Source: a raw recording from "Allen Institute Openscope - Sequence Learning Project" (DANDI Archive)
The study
Head-fixed mice on a running wheel passively watch three 2 s greyscale natural movie clips (A, B, C) while two-photon imaging covers four visual cortical areas at two depths each. It asks whether cortical neurons come to predict a learned sequence, and whether this is common to several areas.

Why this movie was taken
It is one of many routine recordings, not chosen for what it shows. Random-order sessions came before and after A-B-C training; this mouse (703102, female, 148 days, awake) had 5 earlier training sessions on record. Anteromedial visual cortex (AM), 261 µm deep, 53 min into the session. GCaMP6f in upper-layer excitatory neurons (Cux2-CreERT2;Camk2a-tTA;Ai93) brightens when a cell fires. Left: fluorescence, fixed contrast. Right: same field as dF/F against each pixel's median in this clip, 0% black to +47% white; a steadily bright cell is dark here. Flickering speckle is noise. 142 frames, 0-59.32 s, about 0.42 s apart, each averaging 4 raw frames, so fast events blur. Pixels 1.18 µm; smoothed, motion-corrected by the authors. Clips or grey screen change every 2 s from 0.8 s (A, C, grey, B, C, grey, B, C, grey, C, grey, B, A, A...). Recorded running speed is 0 throughout.

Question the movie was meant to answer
Which cells, if any, change in brightness, when, and does this relate to the clip or grey screen shown?

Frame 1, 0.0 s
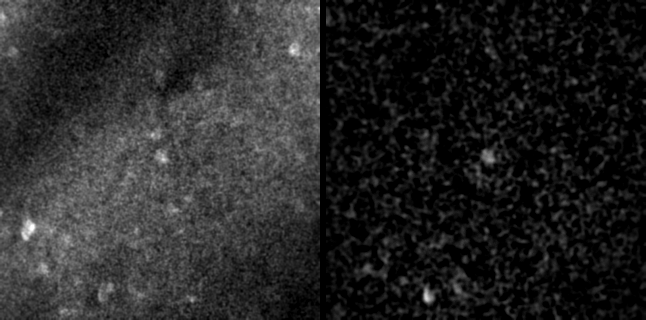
These are excitatory pyramidal neurons of the upper layers in the anteromedial visual cortex of an awake mouse that is sitting still. Each gathers synaptic input from other visual areas, thalamus and its neighbours. When it spikes, voltage-gated channels let calcium in, GCaMP6f binds it and brightens, then dims over a few hundred milliseconds as calcium is pumped out. Brightness therefore reports recent firing, late and smoothed. The experiment asks whether particular neurons follow clips A, B, C or grey screen, and whether learned order shapes their firing.

At this moment the population is mostly quiet, as is usual for the sparse firing of upper-layer cortex. Only two cell bodies stand clearly above their own median: one near the centre of the field and one near its lower edge, where the raw image shows a ring, as expected when GCaMP fills the cytoplasm but not the nucleus. Both have probably fired just before or during this frame. The brightest cells in the raw image, at the left and upper right margins, show no rise, so their glow is steady baseline, perhaps from high indicator or resting calcium. The dark diagonal band is probably the shadow of an overlying blood vessel. Clip B has been on the screen for 1.2 s and gives way to A at 0.8 s, but one frame cannot tell a response to B from spontaneous firing.

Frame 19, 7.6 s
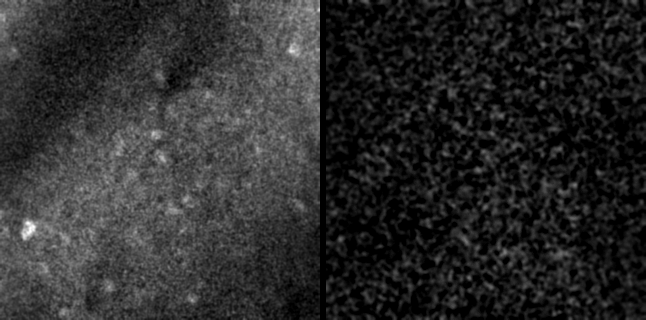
Small, changing sets of neurons fired, with no field-wide burst. A lower-left cell fired strongly at 0.4 s, late in clip B, and was already dimming at 0.8 s as A began. Two neighbouring cells right of centre then rose together at 1.3 s, 0.5 s into A. The upper one went on to its peak at 1.7-2.1 s, almost 50% above its median, which points to continued spiking, while the lower faded; by 2.5 s only a weak signal was left in the upper cell. During clip C (3.8 s) they were quiet while a cell at the right margin, also raised at 2.1 s in A, was active.

By 5.0 s two neighbouring central cells were active, the lower being the one bright at 0.0 s. This is only about 0.2 s into grey, so calcium may reflect late clip C firing, a response to its ending, or spontaneous activity. Both had largely faded by 6.3 s, but the upper one fired again at 6.7 s, just before grey ended.

At 7.6 s, 0.8 s into clip B, no cell body stands out, though faint diffuse signal is higher, possibly from neuropil, the mesh of axons and dendrites, or from stimulus-screen light reaching the detector. With one presentation each, none of these pairings shows stimulus selectivity.

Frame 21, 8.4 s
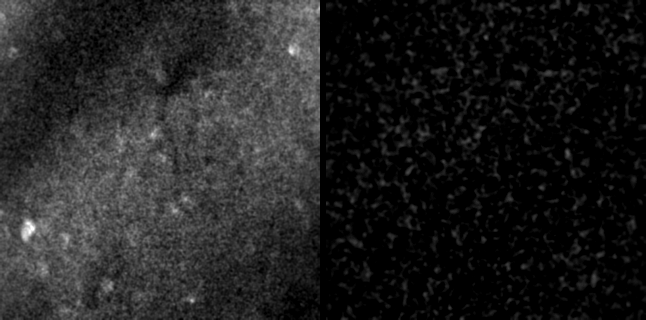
No cell body gave a clear calcium transient as clip B continued, so these upper-layer neurons stayed mostly silent, or fired too few spikes to rise above the noise. In other recordings from this mouse line, single spikes were often missed even at high resolution (detection probability about 0.4; PMC8060029), so some sparse firing could be hidden. One small patch toward the lower right, weakly raised at 7.6 s, was gone by 8.4 s; it barely exceeds the speckle.

The faint diffuse signal noted at 7.6 s fell across the field by 8.4 s. It fell by a similar absolute amount in the dim vessel shadow and in tissue about twice as fluorescent. A drop in neuropil calcium should be larger where there is more labelled tissue, so changing light from the stimulus screen reaching the detector is the likelier cause. The fall is therefore no evidence that clip B suppressed the population.

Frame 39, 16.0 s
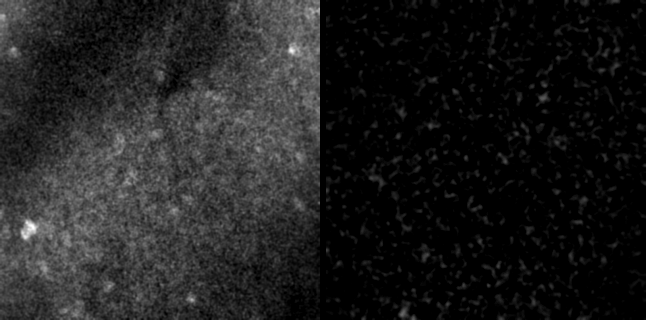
A few different neurons fired in turn, and the stimuli now begin to repeat. A cell left of centre had raised calcium at 10.9 s, about 0.1 s into grey and so probably from late clip C firing. It was brighter at 12.2 s, still in grey, suggesting further spikes, and had faded by 13.5 s. The two central cells bright at the first grey onset did not rise at this one, which argues against a reliable response to grey.

During the second B, a cell at the upper left margin rose by 13.5 s, and a cell in the vessel shadow was active at 13.9-14.3 s, 1.1-1.5 s after onset. The upper cell of the pair right of centre rose only weakly at 14.7 s.

The strongest event came at 15.1 s, 0.3 s into C: the right-margin cell that had been active in the first C fired and was back near baseline by 16.0 s. It was silent through the second C (8.8-10.8 s), so it has fired in two of three Cs, and also once in A, too few to call it C-driven.

Diffuse signal rose at 13.5 s, 0.7 s into B, much as at 7.6 s, by nearly the same amount in vessel shadow and bright tissue. That again fits screen light better than neuropil.

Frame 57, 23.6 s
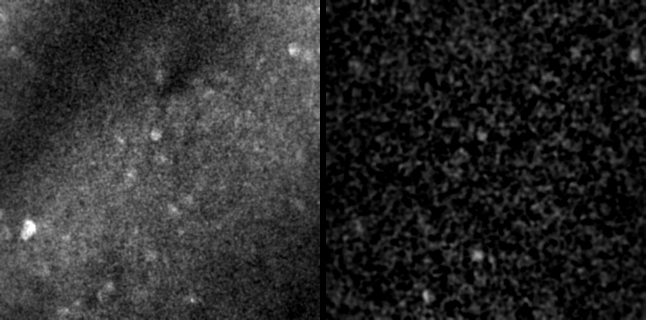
Five neurons were recruited one after another during a grey screen, the clearest group event so far. One, left of centre, already had raised calcium at 16.8 s as grey began, then fired much harder at 17.7-18.1 s. Another right of centre and one at the right edge joined at 18.1 s, and two adjacent right-margin cells by 18.5 s, when the first was already dimming. One of these two is the margin cell of 15.1 s. All were near baseline by 19.8 s. Because they were bright before C began at 18.8 s, C probably did not drive them, and the staggered starts argue against one shared onset response. A spontaneous sequence through shared or recurrent input is likely; a delayed grey response or anticipation is possible. They did not reappear together in the next grey.

Three smaller events followed: a cell at the top edge fired strongly at 20.6 s, late in C; the steadily bright left neuron and a branch beside it rose weakly at 21.5-21.9 s, in grey; and a lower cell began firing at 22.7 s, just before B, peaking at 23.1 s.

At 23.6 s, 0.8 s into B, diffuse signal rose again, in the vessel shadow as well as in bright tissue. This is repeatable with B but may be light from the screen rather than neuropil.

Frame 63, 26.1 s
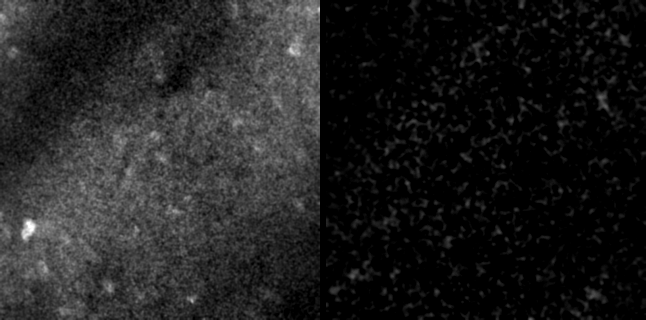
Different neurons fired in succession across the change from B to A. During B, two lower cells were active at 23.6 and 24.0 s, and a left cell joined at 24.0 s. A central cell and one near the right margin peaked at 24.4 s, about 1.6 s into B. The central cell had nearly cleared its calcium by 24.8 s, as A began, while the margin cell dimmed more slowly.

At 25.2 s, 0.4 s into A, two neighbouring cells right of centre brightened, the upper one more. They were fading at 25.7 s and near baseline by 26.1 s, though A was still on, which suggests a brief burst near clip onset. They are the pair that rose at 1.3 s, 0.5 s into the first A, and they stayed mostly silent through the B, C and grey presentations between, making them the best candidates yet for a clip-linked response; two presentations cannot establish it.

Diffuse signal fell between 24.0 and 24.4 s, before B ended, nearly evenly over vessel shadow and bright tissue, so it gives little evidence about neuropil.

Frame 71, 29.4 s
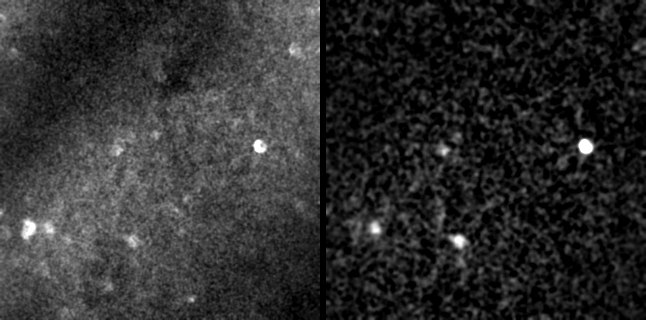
The pair right of centre fired again soon after clip A restarted. Both cells were quiet at 26.5 s and bright at 27.3 s, 0.5 s into the second successive A. This is the third A with both cells raised at 0.4-0.5 s, so an early A-linked response is now more convincing, though still only three presentations. Firing to an A that directly follows another A also argues against the pair signalling only a change of image. The upper cell grew brighter at 27.8 s, suggesting continued spiking, and cleared its calcium by 29.0 s; the lower was nearly back to baseline by 27.8 s. A cell near the lower right corner fired briefly at 28.2 s, late in A.

The two are not locked together. At 29.4 s, about 0.6 s into clip B, the lower cell was the brightest in the field while the upper stayed near baseline. It may respond to more than A, or fire spontaneously.

A cell beside the bright left cell was active from 29.0 s, and two others left of centre joined by 29.4 s as diffuse signal rose. This rise was larger in bright tissue than in the vessel shadow, so unlike the earlier ones it probably includes a real tissue signal, such as neuropil, with screen light, arousal or movement also possible.

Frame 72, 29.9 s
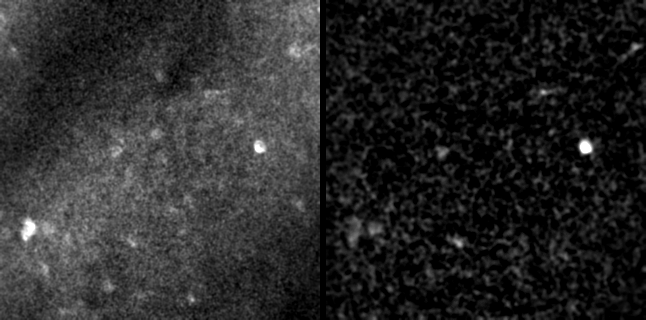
The neurons recruited early in this B clip are going quiet at different rates. The lower cell of the A-associated pair still has strongly raised calcium, about 1.1 s after the 28.8 s switch, so it probably kept spiking; its partner remains near baseline, which again shows the two can fire independently. The three cells to the left have dimmed: the one beside the bright left cell and the lower one have lost about half of their signal within 0.4 s, as expected if they stopped firing and cleared their calcium, and the one left of centre faded more modestly.

Diffuse signal also began to fall, repeating the brief rise and fall seen in each B. It is far too small to account for the cells' fading. Thin processes, probably dendrites or axons, show above the active right cell and near the bright upper-right cell; they may carry calcium signals of their own.

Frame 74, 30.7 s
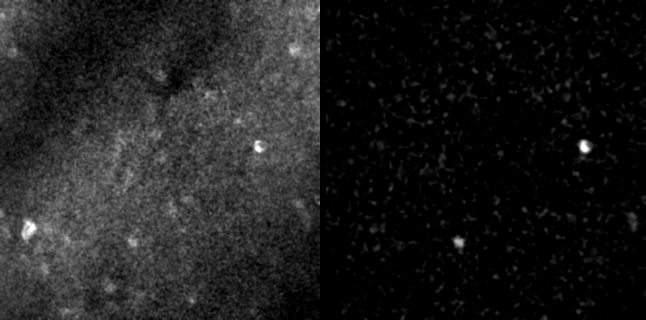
Activity has narrowed to two main neurons as clip B nears its end, about 1.9 s after the 28.8 s switch. The lower cell of the A-associated pair kept high calcium at 30.3 s and dimmed only modestly by 30.7 s, when a ring of cytoplasm showed around its darker nucleus. It has stayed bright since 29.4 s, longer than in the last A, so repeated spiking is more likely than slow clearance of one burst. Its partner stayed near baseline.

The lower cell left of centre did not simply go quiet: it stayed at about half its peak at 30.3 s and 30.7 s while the field around it darkened, so it probably fired further spikes. The other left cells returned close to baseline. A faint rise near the right margin is too weak to call.

Diffuse signal fell further, as it has late in every B so far.

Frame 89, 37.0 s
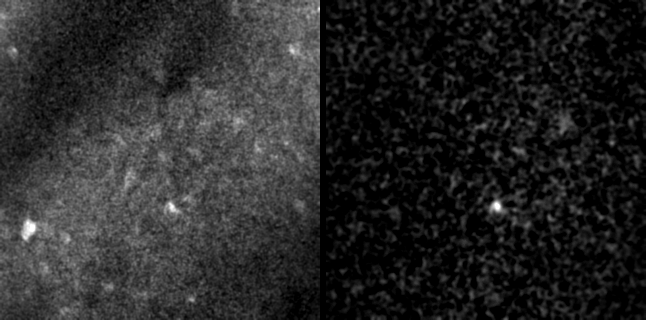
The A-associated pair fired together again soon after clip A returned. The lower cell's prolonged signal had cleared by 32.0 s, in a second B, when a cell inside the vessel shadow was weakly active, joined at 32.4 s by one left of centre. The pair was near baseline at 32.8 s and both cells were bright at 33.2 and 33.7 s, from 0.4 s into A. This is the fourth A in which both fired at that delay. Both had lost most of their signal by 34.1 s. The lower cell then fired a second, stronger burst at 34.5 s, 1.7 s into A, without its partner, and was dimming at 34.9 s.

A cell at the upper left margin was active from 34.1 to 34.9 s, and one left of centre at 34.9 s, 0.1 s into grey, so both probably reflect late firing in A. A single right-sided cell fired strongly at 35.8 s, 1.0 s into grey, and was quiet by 36.2 s. A central cell began to rise at 36.6 s, still in grey, and is strongly active at 37.0 s. Clip A has by then been on for 0.2 s and the upper pair cell shows a first faint rise.

None of these other cells has repeated with one stimulus.

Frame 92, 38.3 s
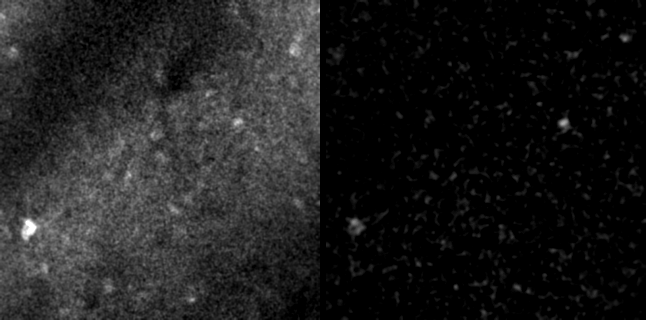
The upper cell of the A-associated pair fired strongly, almost alone, in the next A. Only faintly raised at 37.0 s, it was the brightest cell in the field by 37.4 s, 0.6 s after A began at 36.8 s. It stayed high at 37.9 s, so it probably kept spiking, then lost most of its signal by 38.3 s as calcium was cleared. It has now fired early in all five As so far. Its partner showed at most a slight rise, so the lower cell is the less reliable of the two. This A followed grey, the earlier ones B or A, so the upper cell's response does not depend on one preceding stimulus.

The central cell fell from strong to near baseline between 37.0 and 37.4 s, suggesting a short burst that had ended, far too large a change to come from the accompanying drop in diffuse signal.

By 38.3 s the steadily bright left cell rose modestly and a thin process, probably a dendrite, appeared beside it, consistent with weak firing.

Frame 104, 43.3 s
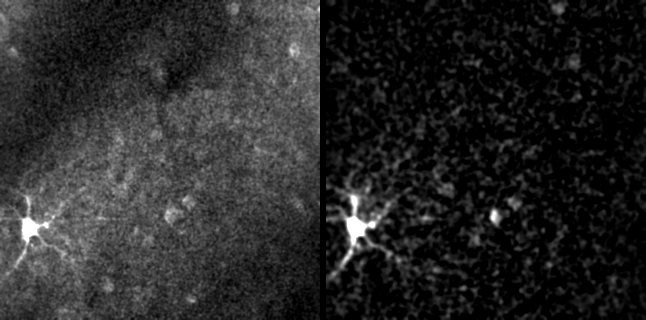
The steadily bright left neuron has fired what is probably a strong burst of spikes. It was near baseline at 42.5 and 42.9 s; by 43.3 s, 0.5 s into grey, its soma and several branching dendrites far exceed their medians. Spikes travelling back into dendrites, opening calcium channels there, could explain this, perhaps with local dendritic spikes; in awake rats, upper-layer pyramidal cells do fire short bursts fast enough for that (PMC3693071). So this cell is not just static glow, and the process seen at 38.3 s was probably its dendrite. Two neighbouring cells below the centre are also raised. One fired first, at 42.9 s; the other is the central cell active at 37.0 s. They are not the pair seen at 5.0 s.

Before this, activity passed between cells during C. One left of centre fired strongly at 39.5 s, 0.7 s into C, and was still bright at 40.0 s with one lower down; a left-of-centre neighbour took over at 40.4-40.8 s. Clip A then began at 40.8 s: the upper cell of the A-associated pair rose at 41.2 s, the lower joined at 41.6 s, and both had cleared by 42.5 s. This is the sixth A with firing in the pair, now following C, the order used in training.

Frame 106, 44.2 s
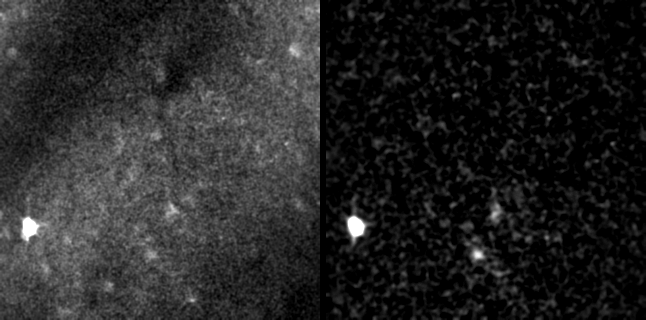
The left neuron is clearing calcium from its dendrites while its soma stays loaded. At 43.8 s the far branches had dropped to about 60% of their peak while those next to the soma had barely dimmed; by 44.2 s the far ones were at baseline and the near ones had fallen to under a third. This order fits the geometry: thin dendrites have more membrane per volume (PMC4107854), so pumps can empty them sooner, while the larger soma holds calcium longer or is refilled by further spikes. The soma is off the top of the display range, so the start of its own decline is hidden. Diffuse signal was steady across these frames and the surrounding tissue shows no clear sign of moving, so the loss of dendritic signal is probably real clearance.

Of the two neighbouring central cells, the upper had faded by 43.8 s, while the other dimmed more slowly and remains weakly raised. A cell below and left of them, the lower cell active around 23 s, brightened only at 44.2 s, 1.4 s into grey, so it was not part of the earlier event. With the screen blank, spontaneous activity is the simplest explanation for all of this.

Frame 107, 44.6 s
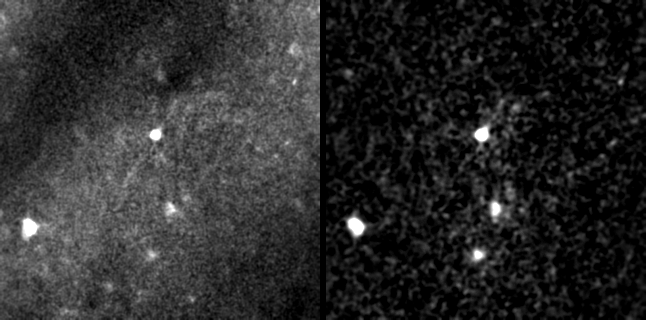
A further neuron has joined late in this grey screen, 1.8 s after the 42.8 s switch and just before B. This cell, above the centre of the field, was near its median at 44.2 s and strongly bright at 44.6 s; it is the upper of the two central cells seen at 5.0 s. A rise that large within one frame points to a burst of several spikes rather than one. Short extensions from its soma are probably the bases of its dendrites.

The central cell I described as fading brightened again, doubling its signal, so it probably fired anew. The lower cell kept its calcium raised, consistent with continued spiking. The left soma remains saturated, though over a shrinking area, while its dendritic stubs fade further, continuing the faster dendritic clearance.

Four cells are now active together although the screen is blank. Diffuse signal rose slightly, and through this grey it was raised in bright tissue but not in the vessel shadow, so shared neuropil activity may accompany them. Their staggered starts argue against one common onset response.

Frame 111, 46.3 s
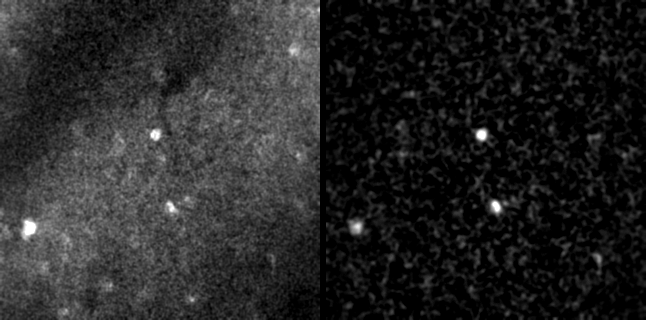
The neurons active at the end of the grey screen are clearing calcium at different rates, while one central cell has fired again in B. The left soma stayed strongly loaded until 45.4 s, then dimmed clearly by 45.9 and 46.3 s. A signal lasting over 2.5 s fits a large calcium load, perhaps prolonged by extra spikes. The cell above centre stayed at the top of the display range at 45.0 and 45.4 s, probably from continued spiking, and was shrinking back by 45.9 s. Because it rose before the 44.8 s switch, clip B did not start its activity.

The lower cell faded from 45.0 s and was near baseline by 45.9 s. The central cell also fell at 45.0 s, but rebounded at 45.4 s, 0.6 s into B, and stayed high. The rebound is several times larger than the rise in diffuse signal, so renewed spikes are the likely cause. It did not fire at this delay in the earlier Bs, so B need not have driven it.

Diffuse signal itself rose at 45.4 s as in earlier Bs, strongly in the vessel shadow too, so screen light probably contributes. A weak, elongated rise toward the lower right at 45.9 and 46.3 s may be a dendrite or an out-of-focus cell.

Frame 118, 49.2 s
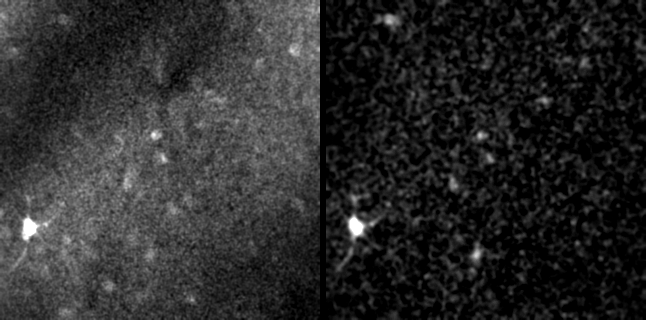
The left neuron has burst again, filling its soma and dendrites with calcium within one frame. It had cleared the earlier load and was near its median at 48.0-48.8 s; by 49.2 s, 0.4 s into clip B, the soma saturates and branches light up above, below and beside it, though at less than half the earlier dendritic signal. The first burst came 0.5 s into grey and this one 0.4 s into B, so no single stimulus explains both; spontaneous or internally driven bursts are more likely. Soma and dendrites brightening this much again supports backpropagating spikes.

Before this, in B and then grey, the cell above centre and the central cell lost most of their calcium by 46.7-47.1 s, while a cell just below the upper one rose briefly. In grey, a cell in the vessel shadow was raised from 48.0 s and stayed so. A lower cell, the one that joined at 44.2 s, began to rise at 48.4 s and peaked at 48.8 s, so late firing in grey drove it, not the switch to B; it was already dimming as the left neuron burst.

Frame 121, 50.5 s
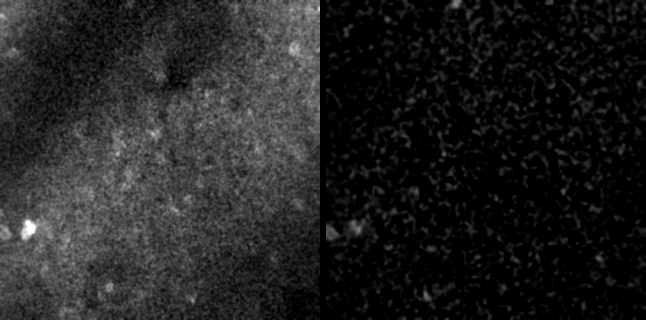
The left neuron stopped bursting quickly and is clearing its calcium sooner than last time. Its soma left saturation by 49.6 s and was only weakly raised by 50.5 s, whereas the 43.3 s load stayed strong for over 2 s. This probably reflects fewer spikes, or no follow-up firing. The dendritic signal was mostly gone by 49.6 s while the soma was still clearly raised, in line with faster clearance from thin branches.

The lower cell and the one in the vessel shadow dimmed at 49.6 s and were near baseline by 50.1 s, so clip B did not sustain them. Two other lower cells and one at the upper edge rose only weakly, and a cell at the left margin appeared at 50.5 s. The central cells weakly raised at 49.2 s faded within a frame.

Diffuse signal stayed up until 50.1 s, then fell before B ended at 50.8 s, by almost the same amount in vessel shadow and bright tissue. That timing has now recurred across the Bs and fits light from the clip itself better than a change in neuropil or arousal.

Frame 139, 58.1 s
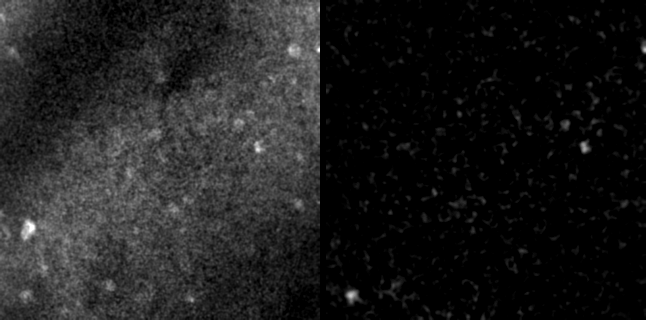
The pair right of centre fired together in both further presentations of clip A, while the rest of the population was sparse. The left neuron's residual calcium had cleared by 51.7 s, with only a small rise at 55.1 s.

The pair stayed quiet through C, then rose at 53.4 s, 0.6 s into A, the lower cell strongly and the upper modestly. Both were high at 53.8 s, mostly cleared at 54.3 s and near baseline by 55.5 s, in B. In the next A the upper cell rose at 57.2 s, 0.4 s in, and the lower peaked at 57.6 s; by 58.1 s they were fading. The upper cell has now fired early in all eight As, after B, A, grey or C alike, and almost never otherwise. The lower fired in seven, plus one long event in B. This makes an A-driven response convincing and does not require a particular preceding clip. Shared input is the likely reason for their pairing.

During B, a left-of-centre cell and one at the upper right were active at 55.5 s, and a lower central cell fired strongly but briefly at 56.0 s. At 58.1 s, late in A, a lower-left cell and one at the right margin were also raised.

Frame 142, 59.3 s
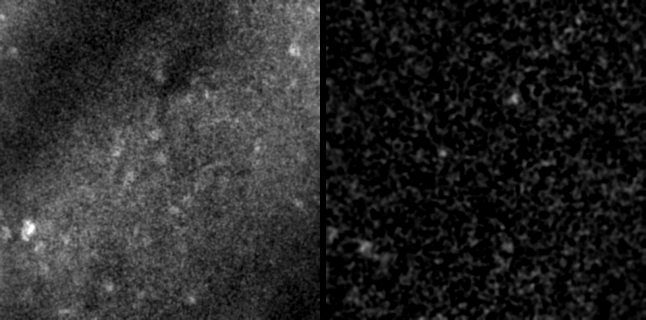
The group active at 58.1 s fell quiet as clip A ended, and a different neuron fired near the switch to B. By 58.5 s both cells of the pair and the right-margin cell were near their medians, and the lower-left cell was only weakly raised. The pair had been declining since 57.6 s, as expected when firing stops and calcium is cleared.

A cell beside the bright left neuron had raised calcium by 58.9 s, about 0.1 s into B, so it probably began firing late in A. It has dimmed by 59.3 s, when a cell above and right of centre and one left of centre are modestly raised. The left-of-centre cell has been active in several Bs (29.4, 32.4, 55.5 s) but also in C and grey, so it is not selective. Diffuse signal is higher 0.5 s into B, as in every earlier B; screen light reaching the detector is the likeliest reason.

Early A-linked firing of the pair is the clearest stimulus-related response: the upper cell fired in all eight presentations of A, whatever came before it.

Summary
Excitatory neurons in upper-layer AM integrate input from other visual areas, thalamus and neighbours. Their spikes admit calcium, which brightens GCaMP6f and is then pumped out. Over 59 s in this still mouse, activity stayed sparse: small, changing sets of cells rose for about 0.4-3.5 s, with no population-wide burst of cell bodies. A pair right of centre fired early in clip A again and again: the upper cell in all eight As, the lower in seven. Each could also fire alone (lower in B at 29.4-30.7 s and again late in A at 34.5 s; upper at 37.4 s). Five cells were recruited in turn during a grey screen (16.8-18.5 s). The steadily bright left neuron filled its soma and dendrites with calcium at 43.3 s in grey, staying loaded for over 2 s, and more weakly at 49.2 s in B. Diffuse signal rose and fell with the clips, mostly by a similar amount in the vessel shadow and in bright tissue, so it is probably largely light from the stimulus screen reaching the detector.

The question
Yes, for one pair of cells. The upper cell rose 0.4-0.6 s into every A (0.8, 24.8, 26.8, 32.8, 36.8, 40.8, 52.8 and 56.8 s), peaking 14-47% above its median, the top of the display range, and stayed at or below 13% through the 22 complete B, C and grey presentations. The lower cell rose in seven of the eight, but also once strongly in B (28.8 s). In a recording of the same field the next day, the upper cell again rose in all seven As and in nothing else, so its A selectivity is well supported. It fired whether A followed B, A, grey or C, so the response looks driven by the clip itself; eight trials cannot show whether the trained C-to-A order changes its size. No other active cell was reliable: the right-margin cell fired in some Cs but also in A and grey, and the left neuron burst once in grey and once in B. The diffuse rise about 0.4-1.2 s into every B is repeatable, but its near-uniform size, and the same time course two weeks earlier while this mouse ran, argue for screen light. Some rises (29.4, 43.3-44.6 s) were larger in bright tissue, so neuropil may add to them.

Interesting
First, the left neuron's dendrites brightened with its soma twice, and at 43.3-44.2 s the far branches cleared before those near the soma. This could reflect backpropagating spikes during bursts and faster extrusion from thin dendrites, which have more membrane per volume (PMC4107854). I am confident of the dendritic calcium and fairly confident of the clearance order, as no focus change was measurable. Faster multi-plane imaging with patch recording of the soma would test it.

Second, the A-associated pair shares a preferred clip yet can separate: the lower cell failed in one A, and fired alone in a B and late in another A. Shared feedforward input with some independent drive, or a direct connection, is possible. The co-activity is well supported, its cause unknown. Trial-to-trial correlations within A across the full session, then paired patch recording or single-cell photostimulation, would test it.

Third, five cells were recruited over about 1.7 s in one grey screen, before C began. This may be a spontaneous sequence, a delayed grey response or anticipation. Confidence is low, as it was not seen in another grey. Checking for its recurrence across the session, with pupil size recorded, would help.

